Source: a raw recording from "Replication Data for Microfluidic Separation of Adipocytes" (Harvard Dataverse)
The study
Adipocytes (fat cells) are large and fragile, which makes them hard to separate by size. The authors adapted deterministic lateral displacement, which uses arrays of pillars to separate cells, to cells this large. The archive also holds Coulter Counter measurements.

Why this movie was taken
It is one of three recordings, from the small-, middle- and large-cell outlets of one device at 20 mbar, made to measure cell size distributions after sorting, not to track cells. This one shows suspended cells in the parallel channels of the large-cell outlet. Species, fat depot and viability are not recorded; the cells are inferred to be unfixed. No fluorescent marker is described: grey is transmitted light (inferred from appearance). Free lipid droplets, if present, cannot be told from cells. Single view, 4x objective, 4 µm per pixel, field 2.05 mm wide, 2 ms exposure. 225 consecutive frames, 0.1086 s apart, cover 0 to 24.3 s, the start of a 54.2 s recording. No stimulus is recorded. Fixed linear contrast, no time binning or shading correction. Flow is undersampled: a freely moving cell crosses half or more of the field between frames and appears in only about one or two, so objects at similar positions in successive frames are different unless stuck.

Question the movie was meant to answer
What sizes are the cells that leave through this outlet?

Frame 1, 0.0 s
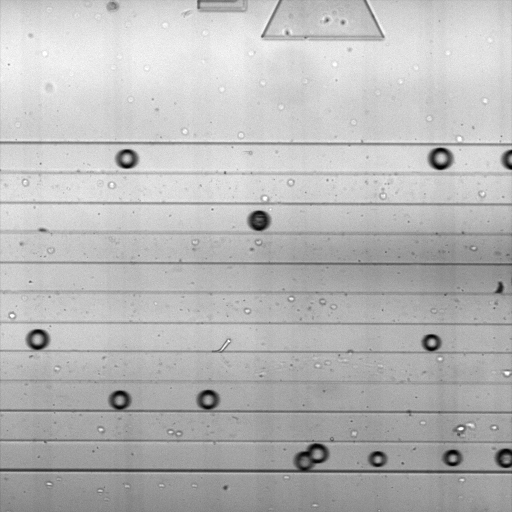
White adipocytes are built around one large triglyceride droplet, which presses the cytoplasm and nucleus into a thin rim beneath the plasma membrane. That makes them large, buoyant and easily ruptured, so gentle sorting is difficult. In deterministic lateral displacement, cells above a critical diameter are bumped sideways at each pillar, while smaller ones weave through with the flow. These parallel channels receive the large-cell fraction, and the recording asks what sizes it contains.

About a dozen round bodies, probably adipocytes, occupy five of the six channels, roughly 70 to 95 µm across in channels about 120 µm wide. Their dark rims and bright centres fit a single lipid core refracting light like a lens, though a free oil droplet would look the same. Most travel singly; two touch or overlap in the last channel, which could be adhesion or chance crowding. One body has a dark, streaked interior, perhaps several droplets or a different focal height. Slight elongation along the flow is probably motion blur during the exposure, not squeezing. The outlines look intact, but viability cannot be judged. The small bright specks lie mostly between channels, and are probably not sorted cells.

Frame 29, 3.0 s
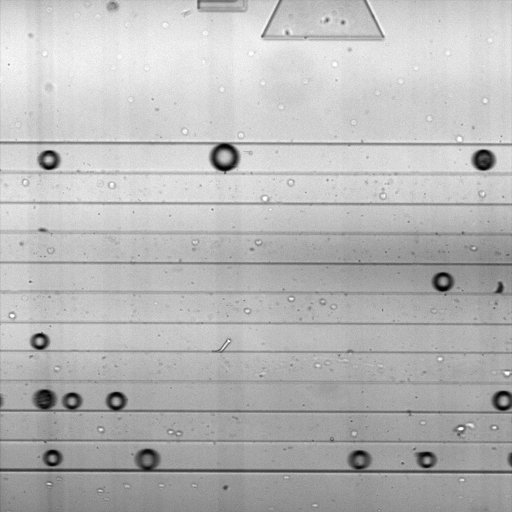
The large-cell outlet is delivering a continuing but irregular stream of new bodies, and the size range is far wider than the first frame suggested. Already at 0.2 s, and again at 0.9–1.1 and 2.3 s, a mottled body fills the first channel; the one at 0.2 s has flattened sides and is about 165 µm long, so the walls probably squeeze it. In the present frame, widths across the flow, where motion blur matters least, run from about 65 to 110 µm. If these are adipocytes with one droplet each, that alone is a four- to fivefold spread in volume, and the wall-filling body at 0.2 s would make it roughly eightfold. Stored triglyceride would account for most of that, although merged oil could look like the largest bodies.

All six channels carried bodies during the interval, so the gap in the third was chance. Some arrived in clumps: small bodies beside a very large one at 0.5 s, and a compact cluster at 1.0 s. Residual tissue adhesion or incomplete dispersal could explain this. A clump may also be displaced like one larger particle, bringing small cells here, but the sorting is not seen.

Dark, mottled interiors recur in different bodies, several of them large. Multiple droplets, surface material, damage or focal height could each produce this; no rupture is visible.

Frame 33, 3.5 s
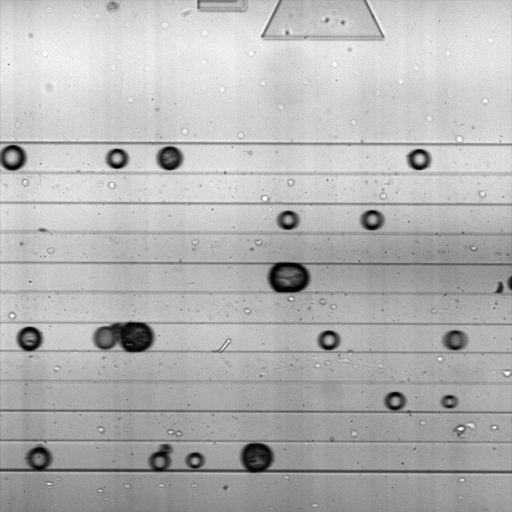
The outlet is again carrying bodies as wide as its channels. The largest now in view, in the third channel, spans the full 120 µm, has flattened sides and is about 160 µm long, more than the roughly 15 µm of blur on small neighbours explains. Here, unlike in the first frame, the walls probably squeeze it, so cross-flow width underestimates the biggest bodies. A lipid-filled adipocyte can deform like a soft drop, but oil merged from ruptured cells would look similar. The smallest body is about 55 µm.

At 3.3 s a wall-filling body led two smaller ones; what is very probably the same trio was 1.3 mm downstream by 3.4 s, more loosely spaced. The leader moved at about 12.0 mm/s and the rearmost body at 11.5, so the trio is not firmly adhered, but these followers are not queuing behind a slower plug either. The two small outlines overlap at 3.3 s, which fits weak contact or travel at different heights. A ragged, ringless cluster in the fourth channel, also apparently seen twice, may be tissue fragments or damaged cells.

The widest bodies are all mottled, but so are some ordinary-sized ones, so size alone cannot explain that texture.

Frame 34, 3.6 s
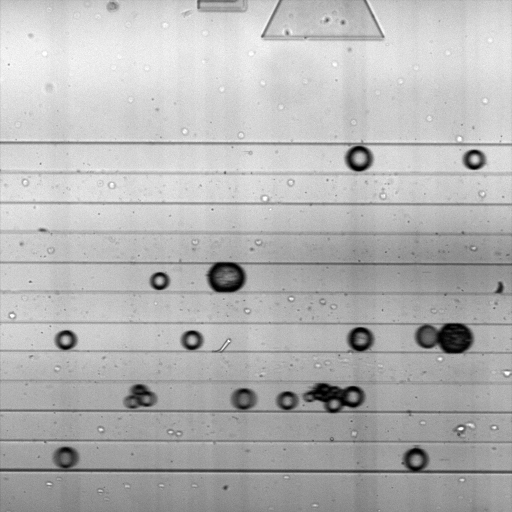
Large bodies are lagging slightly behind smaller ones, as expected when a wide, lipid-rich adipocyte averages the slow flow near both walls. In the first channel an apparently matched pair covers about 1.4 mm in one frame, with the smaller leader pulling ahead. In the fourth, a mottled body and a pale one both close on the dark, wall-filling body ahead, which supports queuing in this group and shows that neighbours can gather without adhesion.

These speeds, about 12 to 14 mm/s, allow roughly 25 µm of blur, so the earlier case for squeezing is weaker than stated, although another wall-wide body in the third channel also has flattened sides.

The fifth channel now delivers a compact trio and a ragged aggregate about 240 µm long. Ringed bodies surround the aggregate's dark core, suggesting adipocytes held by residual matrix or debris, or sticky droplets. Some members look only about 45 to 65 µm wide, so clumping could explain small bodies in this outlet.

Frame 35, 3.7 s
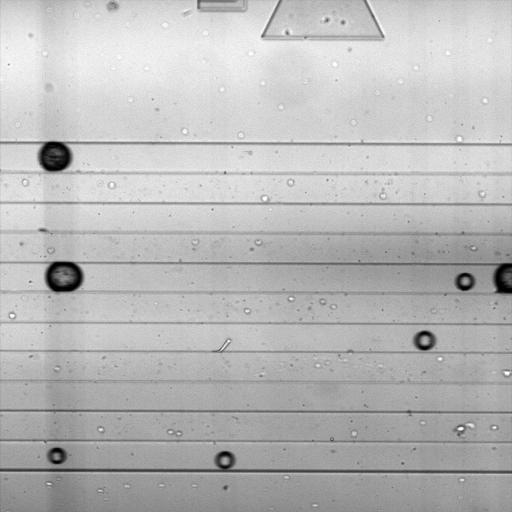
The widest bodies are again travelling more slowly than small ones, and the third channel now shows this in a single pair. The wall-wide body seen at 3.6 s and its roughly 75 µm follower are very probably the same two now near the downstream edge. Their centre spacing has shrunk from about 270 to 190 µm. At roughly 10.6 versus 11.3 mm/s, the small body is catching up before contact, so such pairs can form in flow without adhesion.

Two more wall-wide bodies have arrived, in the first and third channels. The one in the third has flattened sides and is about 150 µm long. At the pair's speed, blur accounts for only about 21 µm, so mild squeezing of a soft, lipid-filled body regains some support. All the wall-wide bodies are mottled, while every smaller one has a clear ring, though merged oil remains possible.

The fifth channel has emptied, so whether its aggregate holds together cannot be tested.

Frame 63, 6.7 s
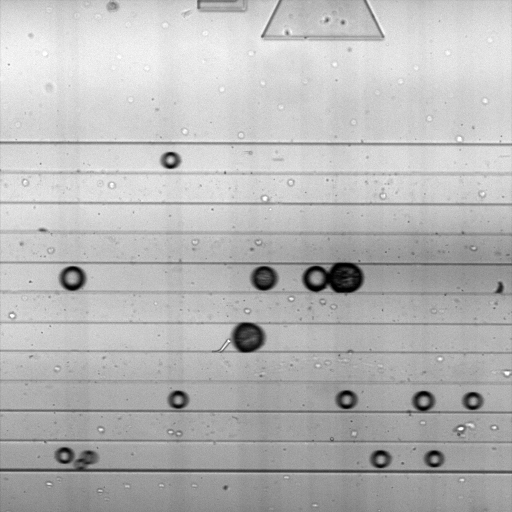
The outlet keeps delivering a mixed fraction: single ringed bodies about 65 to 90 µm wide, probably adipocytes, punctuated by wall-wide mottled ones in the first, third and fourth channels. Squeezing gains further support. At 4.2 s a body in the first channel is about 170 µm long with flattened sides, far beyond about 21 µm of blur, and two others crowd behind it. Merged oil could also look like this.

Texture does not simply follow size, correcting the strict split at 3.7 s: in the third channel a mottled and two ringed bodies are all about 100 µm wide. Lipid organisation, surface material or height could differ.

A ragged aggregate at 4.7 s carries fine strands about 80 µm long, too long for blur alone, perhaps residual matrix fibres holding cells together. A dark crescent has stayed near the third channel's downstream end since the start of the recording, probably adhered debris, with no visible pile-up of bodies behind it.

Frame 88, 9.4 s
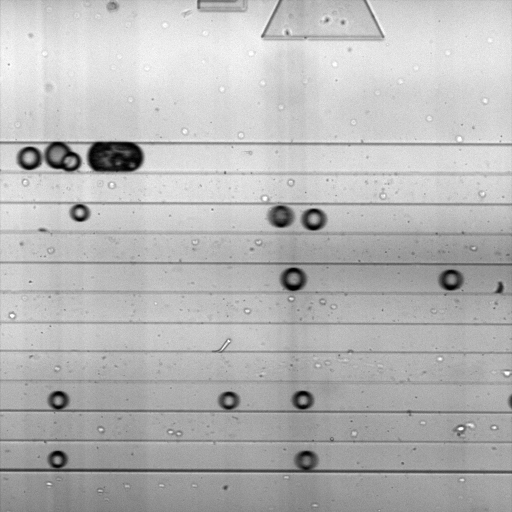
The outlet is delivering bodies irregularly: only three are visible at 9.0 s, while by 9.4 s a plug about 225 µm long fills the first channel, with three smaller bodies close behind. Its flattened sides and length, far beyond motion blur, make wall confinement clear. If its cross-section is roughly round, its volume equals a sphere about 150 to 160 µm across, possible for a very large adipocyte. Bright, ring-like spots inside it fit several droplets or packed cells better, so it may be a compressed cluster or merged oil holding smaller drops.

The follower about 100 µm wide overlaps a 75 µm one, so they probably ride at different heights. Its grey, ringless centre therefore makes focal height a stronger explanation for some of the texture differences.

At 8.0 s a nearly wall-wide body, about 115 µm, had a clear ring, as expected of a single lipid core. This corrects the 3.7 s suggestion that bodies this wide are always mottled.

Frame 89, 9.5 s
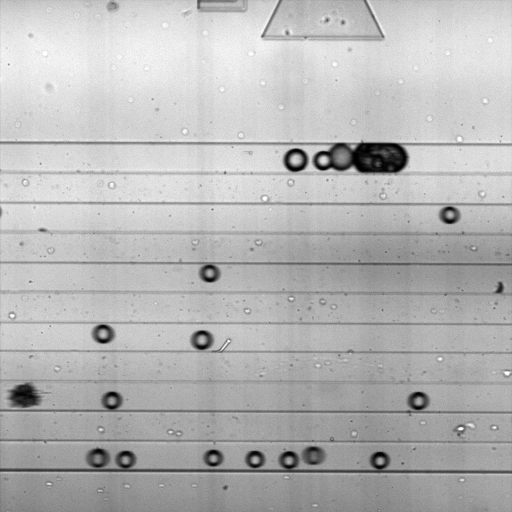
The same train in the first channel has almost certainly moved about 1 mm downstream, and its members changed order on the way. The grey, 100 µm body was behind the 75 µm one. It has now passed it and touches or overlaps the plug's rear, travelling at roughly 10.5 mm/s against 9.3 for the small body and 9.8 for the plug. Passing within an overlapping outline firmly supports different heights and argues against adhesion between these two. The small body probably rides in slower flow nearer the floor or ceiling, so the earlier rule that larger bodies lag holds only at comparable height.

The plug keeps its length and internal spots, so it is mechanically coherent over 0.1 s, although a packed cluster and merged oil remain equally possible. Likely matches in the second and fifth channels move at about 13.5 mm/s, so the plug may be slowing its own channel.

The sixth channel now carries seven bodies, mostly about 70 to 80 µm wide, while a ragged, dark aggregate enters the fifth.

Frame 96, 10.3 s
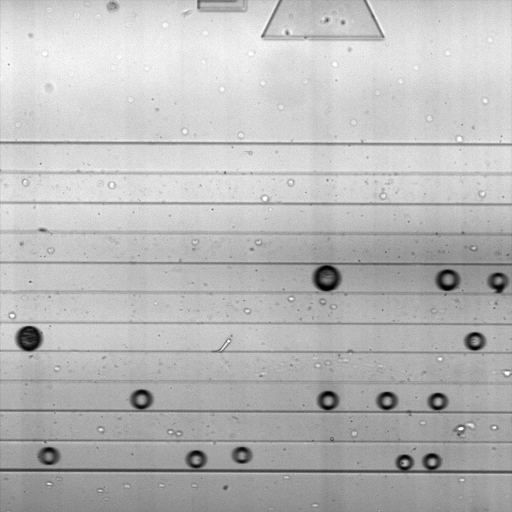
The outlet has gone from a blocked-looking train to another burst of mostly single cells, which shows that the wall-wide plug passed without jamming its channel. By 9.7 s the plug and its followers had left, and later bodies still crossed that channel. The 14 bodies now visible, probably adipocytes, are about 62 to 103 µm wide; the two largest are mottled and the rest ringed.

At 9.7 s a compact trefoil of bodies only about 60 to 70 µm wide appeared, again suggesting that clumping could bring small cells here, though overlap by chance is possible. In the fifth channel, the ragged aggregate probably outran a smaller ringed body, closing a 350 µm gap to about 90 µm at roughly 17 versus 14 mm/s. Size alone therefore does not set speed. Buoyant, lipid-filled cells may float into slower flow near the ceiling, while the aggregate, if heavier with matrix, stays nearer mid-height.

In the third channel, a likely matched pair has separated from about 150 to 200 µm, the smaller body leading, so these two are not adhering.

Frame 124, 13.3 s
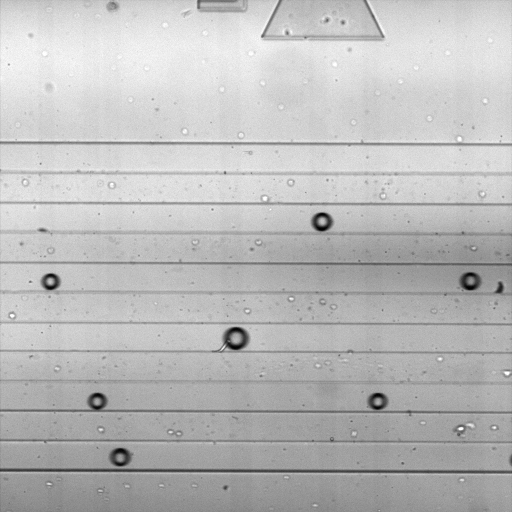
The outlet has thinned from a burst to a sparse stream of single bodies, probably adipocytes. About a dozen bodies are visible up to 11.8 s, three at 12.8 s and eight now, one of them at the field's edge. Uneven loading upstream probably explains this, since every channel is still being used. The whole bodies now visible are about 65 to 90 µm wide, all ringed and well separated. Lone bodies near 65 to 70 µm show that clumping is not needed to explain them here, unless clumps broke apart upstream. A nearly wall-wide body at 11.3 s and a mottled one about 113 µm wide at 11.8 s show that the large tail persists.

In the third channel, the small body overlapping the stuck crescent at 10.3 s had gone by 10.8 s, so it was not captured. In the fourth, a 90 µm body overlaps the wall-anchored fibre while keeping a round outline. It may be passing at another height; one frame cannot show whether they touch.

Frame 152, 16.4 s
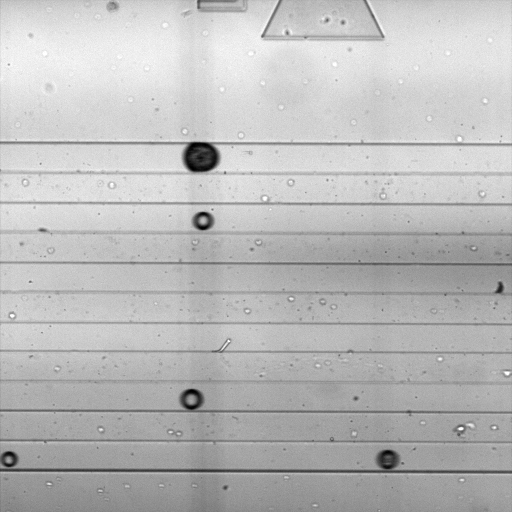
The outlet has filled and thinned again, from four bodies at 13.9 s to about a dozen at 15.4 s and five now; random arrivals could give swings of this size. Most bodies, probably adipocytes, are still about 65 to 105 µm wide. Now a mottled body fills the first channel, about 118 µm wide and 150 µm long with flattened sides. That again fits a soft, lipid-filled body squeezed by the walls, or merged oil. One only about 80 µm wide is also banded and grey, so texture does not follow size alone.

The fourth-channel fibre captured nothing: the overlapping cell had left by 13.9 s, and another overlapping it at 14.9 s had gone by 15.4 s. Bodies only about 20 µm across, perhaps small cells, droplets or debris, crept through the sixth and fifth channels at about 1.5 mm/s. The one in the fifth was far from both side walls, so flow near the floor or ceiling must be very slow.

At 14.9 s a ragged aggregate carried a strand about 150 µm long, nearly reaching the ringed body ahead. At 14.8 s the same strand probably ended nearly 200 µm short of that body, and the aggregate was closing at about 14.7 versus 13.4 mm/s, so the strand, probably residual matrix, does not tether the two.

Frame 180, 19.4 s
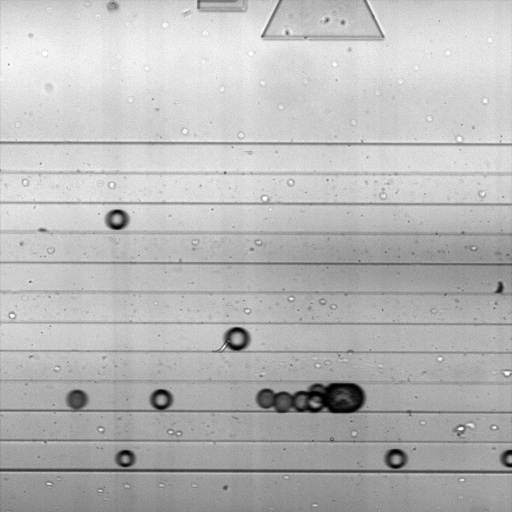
Small bodies, probably adipocytes, now appear to reach this outlet in two kinds of group. In the fifth channel, about five bodies roughly 75 to 80 µm wide crowd behind a wall-wide plug about 150 µm long with flattened sides, which fits queuing behind a slower, squeezed lipid body. Several overlap, and some are grey and ringless, so they probably ride at different heights; the plug could still be merged oil.

Queuing explains less well the compact pack of about seven bodies, each only about 55 to 65 µm wide, in the fourth channel at 17.4 s, or a smaller cluster in the second at 18.9 s. Neither had a plug ahead of it in view. By the next frame the pack had travelled about 1.6 mm, at nearly 15 mm/s, and what remained in view was still packed, so residual adhesion is likelier. This strengthens the idea that clumps carry small cells here, although a lone body of about 55 to 60 µm at 17.9 s shows that clumping is not always evident.

The number in view swings from two or three at 18.4 s to about 13 now, which random arrival could largely explain.

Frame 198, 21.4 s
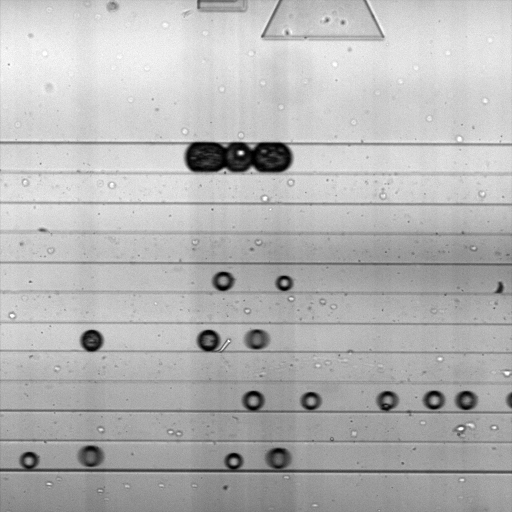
The outlet is crowded again, with 18 bodies, probably adipocytes, against eight at 20.7 s, close to the number seen at 3.5 s. Several of the largest came through the first channel: singles at 19.7, 20.1 and 20.4 s, and now a train of three. That channel has carried most of the wall-wide bodies since 0.2 s. Strong lateral displacement could steer the biggest bodies there, but wall-wide ones have used other channels too.

The train's two outer members are about 160 µm long with flattened sides, each equal in volume to a sphere of roughly 130 to 140 µm if round in section. The middle one, about 110 µm long, is pinched off from both by clear notches. The three have therefore not merged where they meet, as expected of membrane-bound cells, though surface-coated oil drops might also resist merging. Queuing or adhesion could have gathered them.

In the sixth channel, grey bodies look more stretched along the flow than ringed ones, by about 15 versus 7 µm. If this is blur, they ride in faster, mid-height flow, supporting focal height as the cause of greyness.

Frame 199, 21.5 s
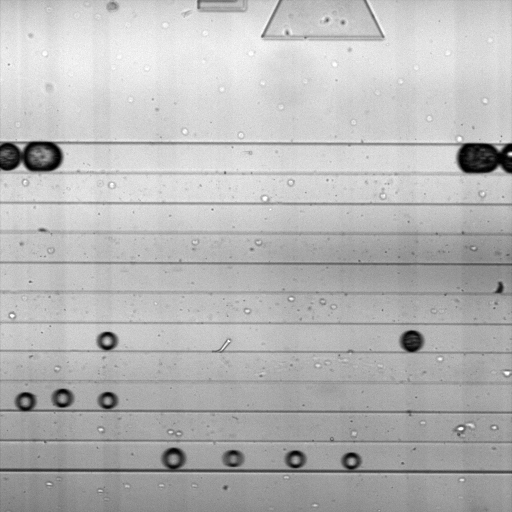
The largest bodies keep arriving through the first channel and still do not merge. The rear two members of the train have moved about 1.1 mm at roughly 10 mm/s, keeping their notch and the rear one's length; the leader has left view. A further close pair follows 1.6 mm behind, its leading body about 160 µm long with flattened sides. Persistent boundaries fit membrane-bound adipocytes squeezed by the walls, though surface-coated oil could also resist merging over 0.1 s. The clustering also strengthens the guess that the biggest bodies are steered here.

The sixth channel tests whether grey bodies ride faster. A small ringed body probably moved 1.3 mm, at 11.9 mm/s, while the grey one just ahead has left, which needs nearly 16 mm/s. That difference predicts about 8 µm of extra blur, matching the earlier estimate, so greyness there probably marks mid-height flow. In the fourth channel, a mottled body likely moved at 11.8 mm/s without losing its texture.

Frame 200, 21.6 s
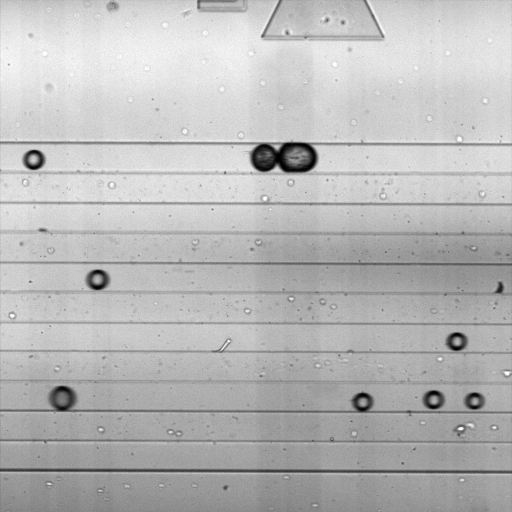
The burst is thinning, from 13 bodies to nine, and the closest pair of large, probably lipid-filled cells stays distinct under confinement. The first-channel pair has moved about 1.0 mm at roughly 9.4 mm/s with its notch intact; the leader is still about 155 to 160 µm long. This second pair repeats the earlier non-merging, although 0.1 s of shared travel cannot separate adhesion from queuing.

The trio in the fifth channel separates unevenly. By the likeliest match, its members, all about 75 µm wide, travel at about 12.4, 13.7 and 13.5 mm/s from rear to front. The rear gap widens from about 150 to 280 µm, while the front one narrows slightly, so the rear pair is not firmly attached. The slowest lies closest to a side wall, where flow is slower.

In the sixth channel, even the rearmost ringed body, about 90 µm wide, has left, requiring at least about 12.9 mm/s; this weakens the 21.5 s link between greyness and speed.

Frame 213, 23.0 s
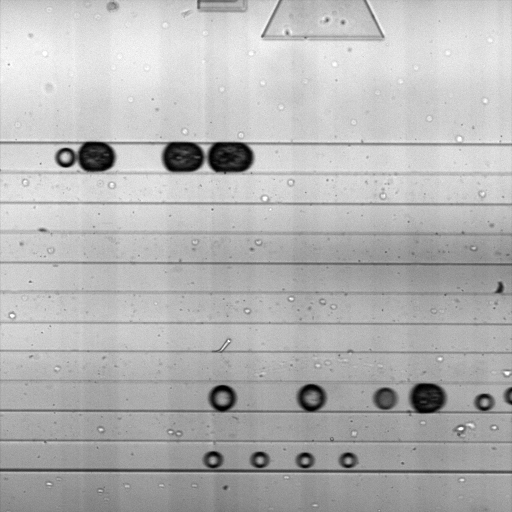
The outlet has filled again, after thinning to about five bodies at 22.3 s, and it now contains some of the largest single bodies so far, probably lipid-filled adipocytes. A touching wall-wide pair at 21.9–22.0 s had already kept its notch over about 1 mm in the first channel, at about 9.5 mm/s, again without merging. Now, in that channel, three wall-wide bodies have flattened sides and are about 150, 165 and 180 µm long. Allowing for blur, the longest equals a sphere of roughly 135 to 145 µm if round in section. A clear gap of about 20 µm separates the front two, so adhesion is not needed to explain this close spacing; a slow leader probably gathers those behind. Merged oil remains possible.

The sixth channel carries only bodies about 65 to 75 µm wide, supporting the guess that channels receive different sizes, but the fifth mixes about 70 µm bodies with a wall-wide one.

A body only about 30 µm wide crossed the second channel between 22.3 and 22.6 s at a steady 7.5 mm/s, overlapping an 80 µm ringed body on the way. It stayed more than 40 µm from either side wall, so such slow travel suggests it rides near the floor or ceiling; it could be a small cell, droplet or debris.

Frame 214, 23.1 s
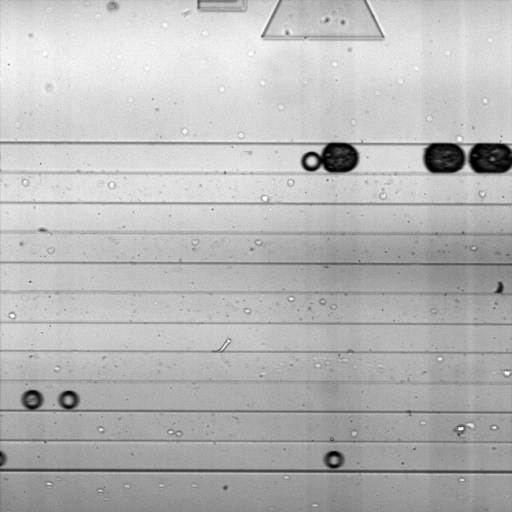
The large-body train in the first channel is splitting into two parts, without merging or firm attachment across the whole train. The front two wall-wide bodies, probably lipid-filled adipocytes, move about 1.05 mm at 9.6 mm/s and keep their narrow gap. The rear one manages only about 9.0 mm/s, so its spacing from the body ahead grows from about 350 to 420 µm. This weakens the 23.0 s idea that the leader gathers those behind it. The rear body is also the shortest, so length alone does not set speed; friction or how much fluid slips past may differ.

The small ringed follower has closed its narrow gap and shifted about 10 µm toward one wall, so their outlines now touch. Queuing and deflection by the plug explain this without adhesion, though overlap at different heights remains possible.

All earlier bodies have left the fifth channel, requiring at least about 11 mm/s, so the plugs probably slow their own channel.

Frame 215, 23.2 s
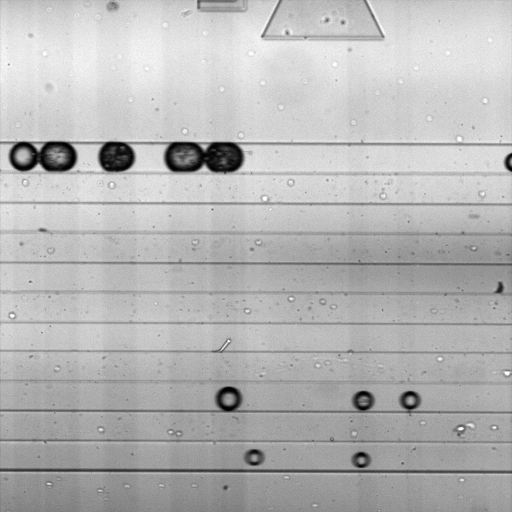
The outlet is delivering its longest run of very large bodies yet: five new ones, probably lipid-filled adipocytes, crowd the first channel, strengthening the idea that the biggest are steered here. Four are about 145 to 160 µm long with flattened sides. Notches separate the touching pairs, so they have not merged, though surface-coated oil is still possible. The rearmost, about 115 µm wide, has a broad clear centre. If confined bodies this size ride at similar heights, focal height explains the differing textures poorly; multiple droplets or surface material may contribute.

The small follower that touched the earlier plug has slowed from about 9.0 to 7.5 mm/s, while the new train's leader needed at least 9.0 to arrive. The plug itself has left view, which needs only about 7 mm/s. It could therefore still be just ahead of the follower, and whether the two stayed in contact cannot be told.

In the fifth channel, the streaked body keeps its interior at 12.2 mm/s, while the one ahead pulls away at 12.6.

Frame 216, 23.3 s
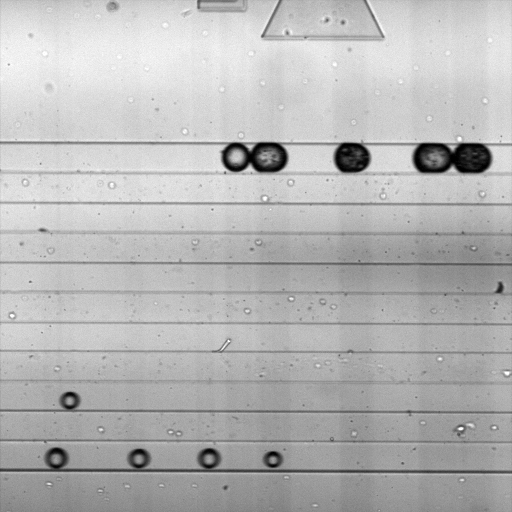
The first-channel train of large, probably lipid-filled adipocytes is stretching out, but its two touching pairs stay together. The front pair travels at about 9.2 mm/s, the lone body behind it at 8.7 and the rear pair at 7.8, so the open spacings grow from about 270 to 325 µm and 235 to 330 µm. Within each pair, the spacing hardly changes and the notch persists, which fits weak adhesion or coupling through the fluid between them. Each body also keeps its texture over nearly 1 mm, including the rear one's clear centre.

Because these bodies share one channel's flow, their different speeds probably reflect leakage past them or wall friction, so wall-wide bodies need not share a pace.

The sixth channel now carries four separate ringed bodies, about 70 to 85 µm wide, further supporting the guess that size differs between channels.

